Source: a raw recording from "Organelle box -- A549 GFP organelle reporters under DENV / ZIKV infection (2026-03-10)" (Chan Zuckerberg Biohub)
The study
Live A549 human lung adenocarcinoma cells, each well carrying one GFP-tagged organelle marker (NPM1, H2BC21, ACTB, SLC3A2 or G3BP1), were imaged in 3D every 6 hours on a spinning-disk confocal in two uninfected wells, a Dengue-infected well and a Zika-infected well.

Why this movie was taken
It is one of 16 fields of Zika well D4 with the SLC3A2 marker, part of a collection recording organelle reporters under infection; it was not chosen for what it shows. Left panel: GFP-tagged SLC3A2, a plasma membrane marker, as a maximum projection that may not span the cells' whole depth (gamma 0.7, fixed contrast; the brightest parts can saturate). Right panel: label-free phase of the same field, one plane. 0.353 µm per pixel. Only 4 frames, at 0, 6, 12 and 18 h after the first; filming began a few hours after virus was added, exact delay and dose not given. No channel reports which cells are infected. Cells can move, divide or detach unseen between frames. Bleaching, drift and focus are not corrected. Uninfected (A4, B4) and Dengue (C4) fields share the layout and contrast; fields of one well may overlap and are not independent replicates.

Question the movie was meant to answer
In a Zika-exposed well, do the SLC3A2 signal, cell shape or cell number change over 18 h, and if so, how?

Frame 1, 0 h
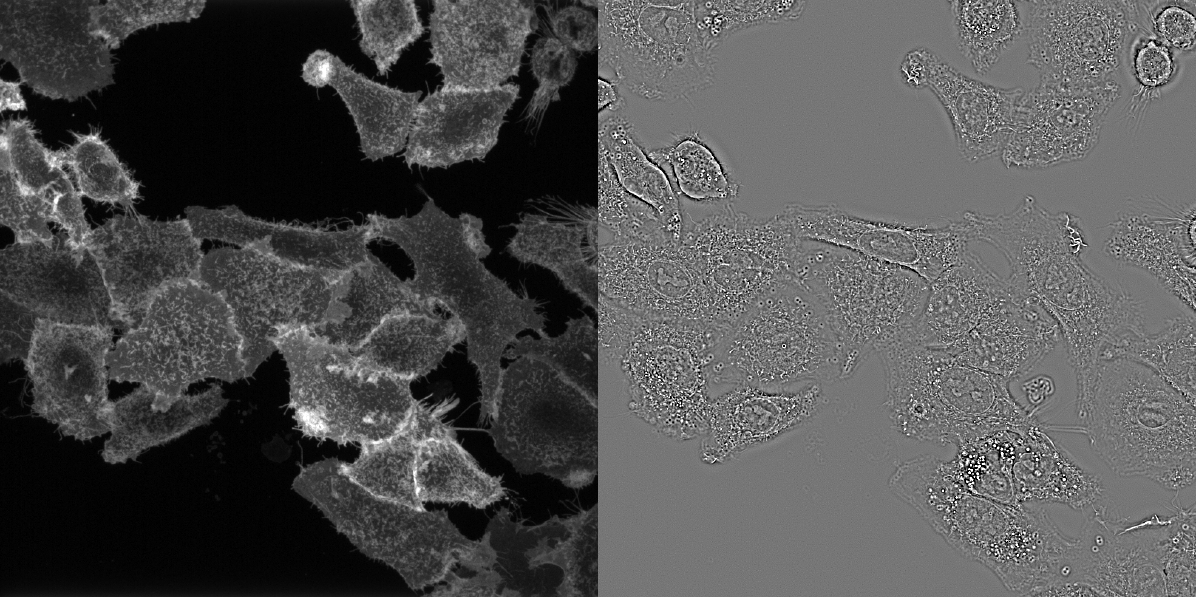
These A549 cells are flat, motile lung epithelial cells, and their GFP-tagged SLC3A2 (CD98 heavy chain) marks the plasma membrane. From other work, SLC3A2 pairs with light chains such as LAT1 to carry amino acids, and it also supports integrin signalling, linking nutrition to adhesion. Zika enters by endocytosis and replicates on ER membranes. In permissive cells it can later cause vacuolation, rounding and death, so the experiment asks whether the surface, shape or number of these cells changes.

At this point most cells are well spread and attached, in a loose island with open substrate around it. SLC3A2 lies across their surfaces in short, bright flecks, probably microvilli and small folds, and it runs out into filopodia. It is stronger along many contacts and ruffled edges, where membrane stacks up in projection. Its level varies between neighbours, which could reflect expression or cell height.

A few cells differ: a rounded pair near the upper edge trails long retraction fibres, consistent with division or detachment, and one tapering cell ends in a bright knob. A lower cluster holds many refractile granules or vacuoles. With no infection marker and no earlier frame, none of this can be assigned to Zika; it is the baseline.

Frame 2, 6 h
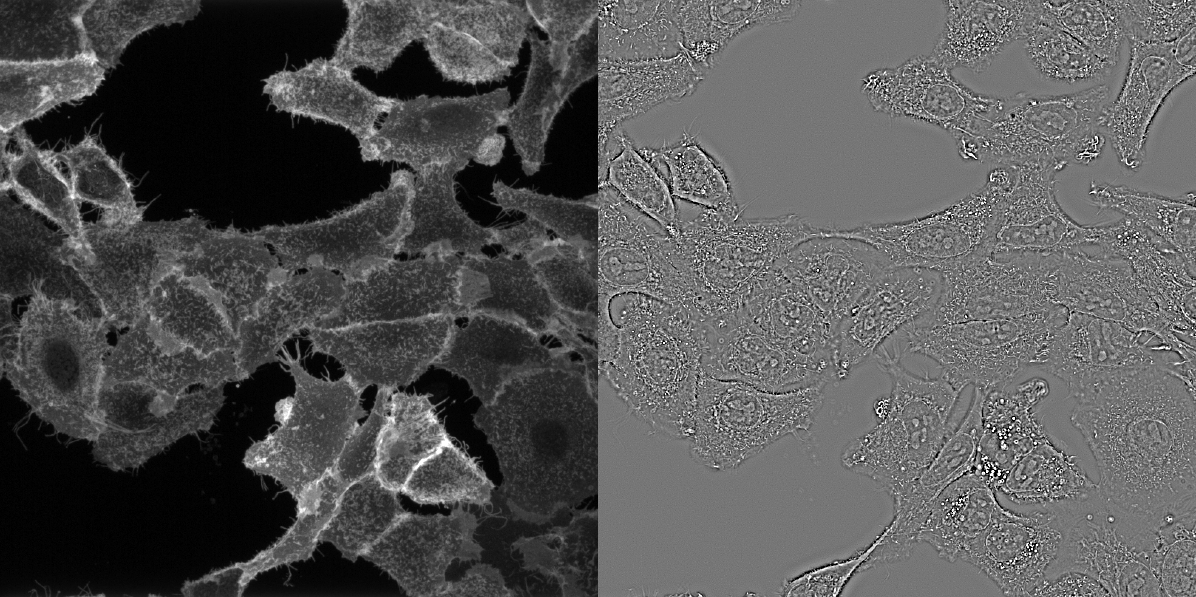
The A549 cells spend these six hours dividing, crawling and re-forming contacts, with no sign of a general cytopathic response. The rounded pair near the upper edge is gone, and flat, elongated cells occupy its place, which favours mitotic exit and respreading over death, though replacement by migrating cells cannot be excluded. Beside them, a compact cell with one nucleus is now two cells, each with a nucleus, that share a straight SLC3A2-lined border. The flat granule-bearing cell below the granule-rich pair has also given way to two granule-bearing neighbours. Both are probably divisions completed between frames, so cells here still pass through the cycle, including at least one that carried granules.

The upper group, separate at 0 h, is bridged to the main island. A spindle-shaped cell stretches onto open substrate below, and a star-shaped cell remains tethered to its neighbours by SLC3A2-lined fibres, probably left by retraction. The tapering cell has broadened, and its nucleus has moved roughly 10 µm toward the end that carried the bright knob. The knob was therefore probably a ruffle at an advancing front rather than a contracting tail.

SLC3A2 remains at the surface, in flecks and along contacts, and the area it covers rises from about 56 to 66% of the field through spreading, division and entry of cells. The granule-rich pair keeps its strong signal and shared border. Zika may be replicating without visible damage, or few cells may be infected.

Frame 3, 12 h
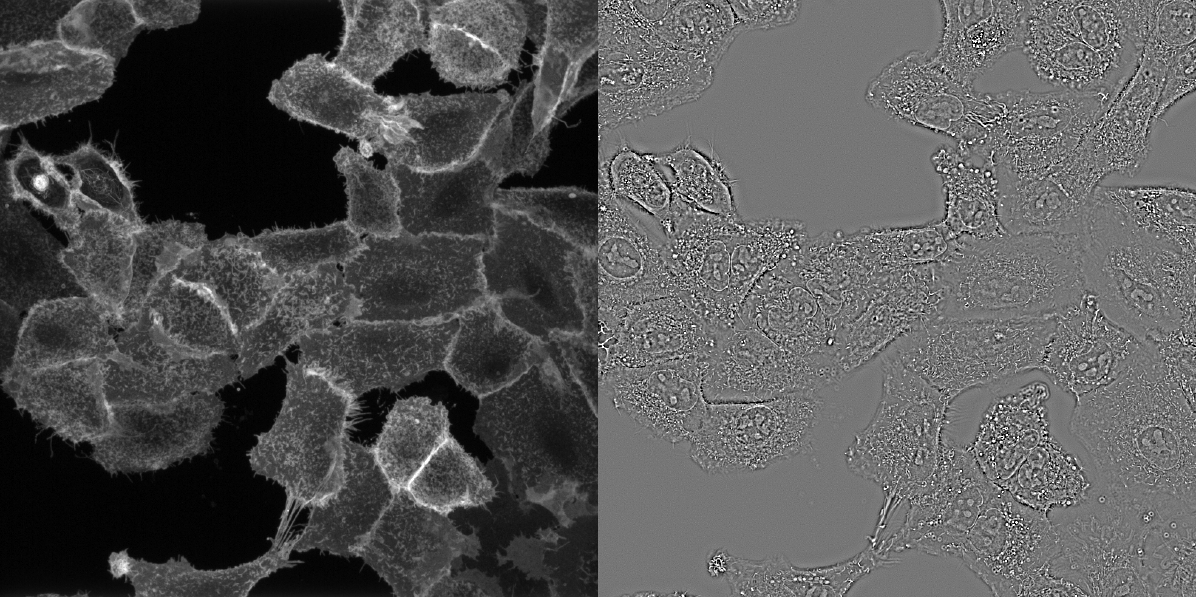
The epithelial island fills in by probable division while many of its contacts tighten. The large cell at its lower-left corner, with one nucleus at 6 h, is now two cells separated by a straight SLC3A2-lined border. The cell beneath the small left-edge pair has likewise become two nucleated neighbours. An elongated cell along the upper margin has given way to a shorter one and a small upright partner, probably its daughters. Proliferation at this rate would not be expected if most cells were failing.

Toward the centre and right, cells spread and seal against one another, so many slits and overlapping lamellae have given way to continuous borders, probably as adhesions mature. The change is not uniform: left of centre, one cell still overlaps its neighbour, and SLC3A2 is stacked there in a thicker, brighter seam than at 6 h. At the margins cells still crawl. The star-shaped cell has exchanged its upper tethers for a fringed side edge, and a cell below is joined to it by taut, probably retraction, fibres.

The granule-rich pair survives, now compact with a straight, bright shared border, which again argues against those granules marking imminent death. In the small pair at the left edge, one cell has gained a bright round SLC3A2 body over its darker interior. It could be internalised membrane, an engulfed fragment or a surface bleb; projection cannot distinguish these.

SLC3A2 per covered area is almost unchanged, so there is still no general cytopathic effect, though infection itself remains unreported.

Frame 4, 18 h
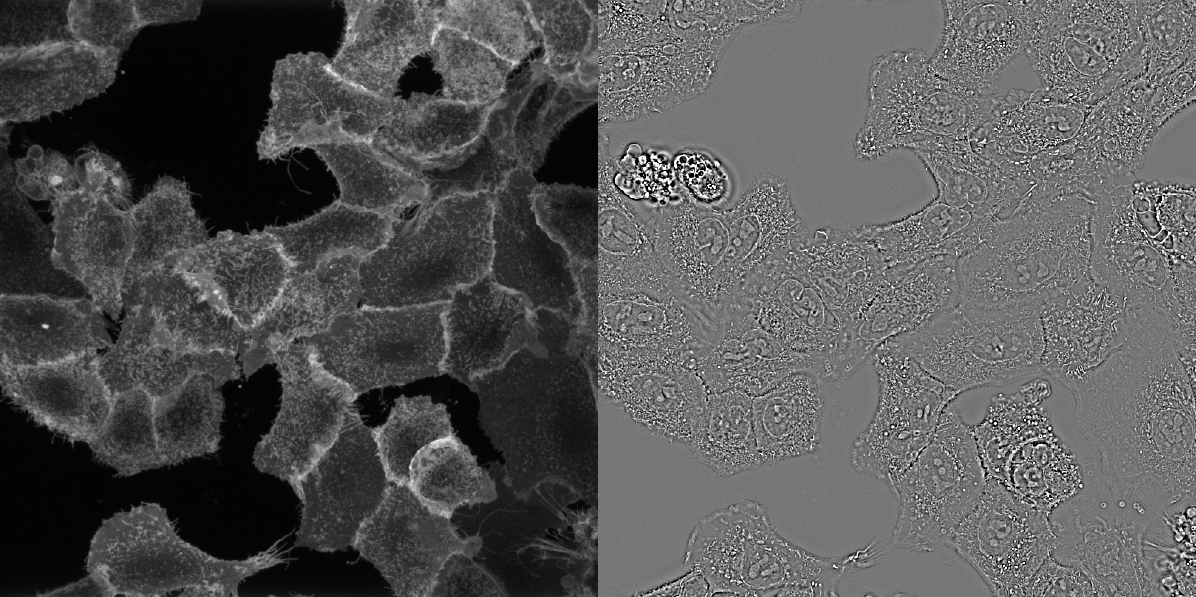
The first clear death in this field is local: the small pair at the left edge has collapsed into refractile, blebbed clusters, with SLC3A2 now outlining clustered vesicles rather than a spread cell. This looks like apoptosis, in which caspases drive actomyosin contraction and blebbing, though secondary necrosis is possible. At the lower-right edge, where flat cells lay at 12 h, another granular, refractile cluster has drawn in, with SLC3A2-lined fibres radiating from it; it may be a further dying cell, but the frame cuts it off. In other work, Zika-infected A549 cells lacking RIG-I shrink and bleb, while wild-type cells at low dose kept their confluency for days (PMC7349056). Without an infection marker, these deaths cannot be assigned to the virus.

In the granule-rich pair, the straight border has given way to a curved SLC3A2 rim around one rounded cell, which may be contracting, overriding its neighbour or being engulfed. The shared border is also weaker than at 12 h, so the pair is no longer stable, although neither cell has broken up.

Elsewhere, cells stay spread with SLC3A2-lined borders. One lower-left cell is replaced by two smaller neighbours sharing a straight border, probably daughters, and the lowest cell has broken free of the star-shaped cell, trailing fibres. SLC3A2 per covered area is about 7% lower than at 12 h, too small a change to separate from focus or bleaching. Growth and migration continue, with cover at about 72% of the field.

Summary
A549 cells hold SLC3A2 (CD98 heavy chain) at the plasma membrane, where, from other work, it supports amino acid transport and integrin signalling. Here its distribution traces how the cells spread, touch, divide and die. At 0 h the cells form a loose island, with SLC3A2 in surface flecks, filopodia and ruffled contacts. By 6 h the upper group has bridged to the island, a rounded pair has given way to flat cells, probably after mitosis, and two other cells have each been replaced by a pair. By 12 h three more cells have probably divided, and many central cells meet along continuous borders while marginal cells still crawl and pull retraction fibres. By 18 h one further lower-left cell has probably divided and the lowest cell has separated. The small left-edge pair, intact at 12 h, has collapsed into refractile, blebbed remains, probably by apoptosis, and a granular cluster at the lower-right edge may be another dying cell. Overall, migration, contact formation and probable division outweigh local death.

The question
Partly answered. SLC3A2 remains at the surface in all four frames. Its mean level per covered area stays within about 3% to 12 h, then falls about 7% by 18 h. A second field of the same well fell about 11% in that interval, whereas four uninfected fields changed by only about -3 to +2%. This is a lead, not a demonstrated viral effect, because wells differ in density and focus and bleaching are uncorrected. Many slits and overlaps become borders by 12 h, but at least one left-central overlap instead becomes brighter. Shape changes mostly reflect spreading, crawling and division; only the left-edge pair clearly becomes apoptotic in form (12 to 18 h). SLC3A2-covered area rises from about 56 to 66, 70 and 72% of the field, and about six single cells are replaced by pairs (identity between frames is inferred), against two clear deaths. Uninfected fields also expand, from 35–41% to 58–63%, starting sparser. The frames argue against widespread cytopathic effect by 18 h. In other work, infected A549 layers began to lose impedance at about 24 h after infection, and later at lower dose (PMC9431523), so this recording may end too early. The second Zika field also has a blebbed dying cell at 18 h and none was evident in the four uninfected fields, but such few events cannot be assigned to Zika.

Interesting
1. The granule-rich pair goes from a straight border at 12 h to a rounded cell within a curved SLC3A2 rim at 18 h, as its border signal falls by about a third. This could be entosis (one live cell invading another) or simple overlap. Uninfected wells contain similar granule-laden pairs, which last 18 h, and similar curved rims, so neither feature points to infection. Confidence in entosis is low; faster 3D imaging, E-cadherin staining and ROCK inhibition would test it.

2. The left-edge pair was already compact at 0 h, and its interior SLC3A2 signal dimmed inside bright rims by 6 and 12 h, before its collapse. One cell also held a bright body at 12 h. Early retraction or membrane internalisation might precede death, but tall cells cut off by the projection look similar: an uninfected cell kept the same dark centre for 12 h and then rounded without blebbing, and another with a bright body spread out again. Confidence that either sign predicts death is low; full-depth stacks with caspase and endosome reporters, plus Zika envelope staining afterward, would help.

3. A compact upper cell with one nucleus at 0 h is a pair by 6 h, and their straight shared border brightens by about a quarter at 12 h, then returns to its earlier level at 18 h. SLC3A2 may stack up at a tall interface between new daughters, then thin as they spread. Confidence is moderate for the division and for the change; lineage tracking with H2BC21 and a membrane dye would test it.

